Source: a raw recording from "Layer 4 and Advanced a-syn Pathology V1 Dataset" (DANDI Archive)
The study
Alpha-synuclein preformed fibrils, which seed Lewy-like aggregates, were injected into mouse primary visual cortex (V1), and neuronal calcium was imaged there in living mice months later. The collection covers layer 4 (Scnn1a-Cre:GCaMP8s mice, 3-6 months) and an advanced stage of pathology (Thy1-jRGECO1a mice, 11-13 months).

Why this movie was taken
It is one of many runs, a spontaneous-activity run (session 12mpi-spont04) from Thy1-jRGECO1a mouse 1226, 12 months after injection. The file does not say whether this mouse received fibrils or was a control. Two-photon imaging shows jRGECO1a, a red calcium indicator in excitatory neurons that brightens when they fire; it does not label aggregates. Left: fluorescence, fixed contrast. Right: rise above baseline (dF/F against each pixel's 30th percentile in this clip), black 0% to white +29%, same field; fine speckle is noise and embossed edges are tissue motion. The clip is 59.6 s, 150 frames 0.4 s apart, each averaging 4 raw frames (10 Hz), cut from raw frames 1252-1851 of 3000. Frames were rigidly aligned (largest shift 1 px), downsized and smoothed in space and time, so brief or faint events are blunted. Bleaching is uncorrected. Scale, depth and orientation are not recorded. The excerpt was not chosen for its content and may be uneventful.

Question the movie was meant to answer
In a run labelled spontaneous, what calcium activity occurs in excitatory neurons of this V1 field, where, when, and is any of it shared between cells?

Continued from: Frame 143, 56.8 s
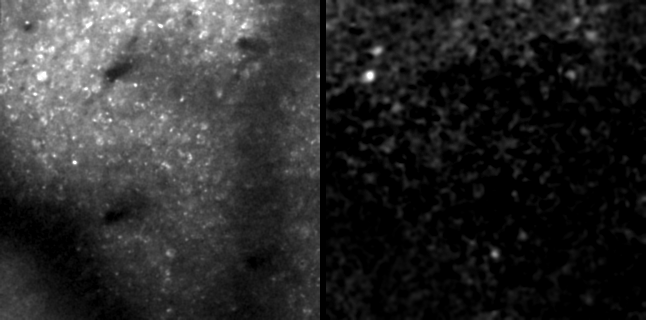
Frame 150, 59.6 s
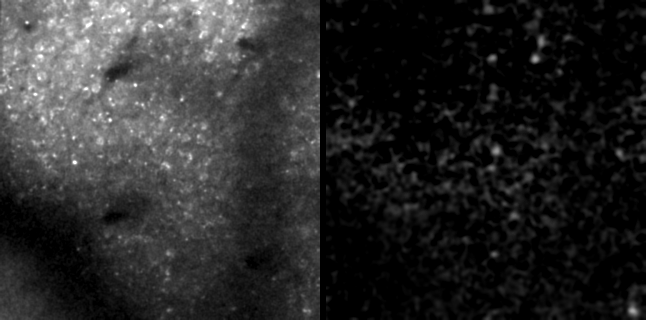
The excitatory network ends the clip as it ran throughout, with neurons handing activity on rather than firing in step. The dominant neuron in the brightest tissue and its weaker neighbour fade from 57.2 s and are nearly gone by 58.4 s, as expected when calcium is cleared after spiking. The lower neuron doesn't simply dim: it rebrightens slightly to 57.6-58.0 s, then stays faintly lit, which supports renewed spiking.

From 58.4 s, firing shifts to the upper and middle tissue. One upper source gives way to a close neighbour by 58.8 s. A pair near the upper vessel and a mid-field neuron then peak at 59.2 s, and all weaken as a corner cell brightens at 59.6 s. The same vessel pair lit together at 54.8 s, so its coincidence more likely reflects shared input than a single chance overlap, though two joint events are still few.

The haze holds in the upper tissue for about two seconds, then reappears as a mid-field band while the field stays nearly still sideways; regional neuropil activity or slow movement in depth fit better than a brief scanning jerk. Overall, firing is sparse and clusters loosely more than unrelated cells should, with some neighbours co-active but no clear network-wide synchrony. With treatment unknown, this can't be tied to alpha-synuclein pathology.

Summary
Excitatory neurons in this V1 field signal spiking through calcium entry, which jRGECO1a reports as a fast rise followed by clearance. Recurrent excitation, inhibition and inputs outside the movie set which cells reach threshold. At 0.0 s one cell fires in a nearly silent network. Brief, staggered transients then move between cells, with looser clusters at 16.8-20.0, 22.4-23.2, 32.4-33.2, 37.2-41.2, 48.8-51.2 and 54.8-55.6 s and near silence at 15.2, 26.8-27.2 and 44.0 s. The tightest local group builds from 33.6 to 34.8 s among neighbours in the brightest tissue and dissolves cell by cell, with the last still bright at 36.0 s. One lower neuron fires again and again (9.6, 13.6, 30.0, 48.0 and 54.8 s); its largest response starts at 36.8 s, builds to 38.4 s and is still visible at 40.0 s, probably a spike train. Single cells dominate at 27.6 and 56.8 s. A diffuse haze comes and goes and peaks at 40.4 s. It rises with the number of active cells but does not follow sideways movement of the field, so neuropil calcium is the likelier main source, although movement in depth isn't excluded and strong somatic firing can occur almost without it. The clip ends with sparse firing in the upper tissue and a corner cell.

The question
The movie answers partly. Where and when are fairly clear: sparse, mostly brief somatic transients occur throughout the minute and across the field, including the dimmer lower tissue (47.6 s). Sharing is loose. Across about 70 of the brightest sites, the number active at once varies more than when each trace is shifted randomly in time, and it rises and falls with the haze, so a slow shared drive is likely, perhaps arousal. But onsets and offsets usually differ, and even the most crowded moments, with at most 12 of those sites clearly active, are not network-wide synchrony. Neighbours are co-active at 34.8 s, and a pair near the upper vessel lights together at 54.8 and 59.2 s. Movement in depth and 0.4 s sampling with smoothing prevent a firm claim of coupling. Faint or single-spike events may be missed. Nothing here shows what drove the firing, and with treatment unknown and aggregates unlabelled, it says nothing about alpha-synuclein's effect.

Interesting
1. Neighbouring neurons joined within about a second at 33.6-34.8 s but stopped separately. The two that touch have each fired without the other (8.4 and 30.4 s), so this is more likely a local subnetwork with shared input than one cell's soma and process. I'm fairly confident of co-activity, not of coupling. Test whether the group recurs across the full run against time-shuffled traces, and trace the touching pair in a z-stack.

2. One lower neuron stayed active for over 3 s (36.8-40.0 s), far longer than most. A long spike train is likelier than slow clearance, because the same neuron's other bursts fell by about half within 0.4 s (10.0-10.4 and 14.4-14.8 s), and the indicator itself halves in under 0.2 s in V1 of these mice (PMC6181368). Duration is secure; spiking isn't measured. Confirm with targeted electrical recording.

3. Many bright puncta stay steady while nearby cells flash, best seen by comparing 0.0 and 59.6 s. They could be lysosomal indicator, which is bright and unresponsive in other work (PMC4846379), or lipofuscin in ageing neurons. Their steadiness is clear; their identity is a guess. Test with spectral imaging and post-mortem LAMP1 staining, adding phospho-synuclein to check for aggregates.

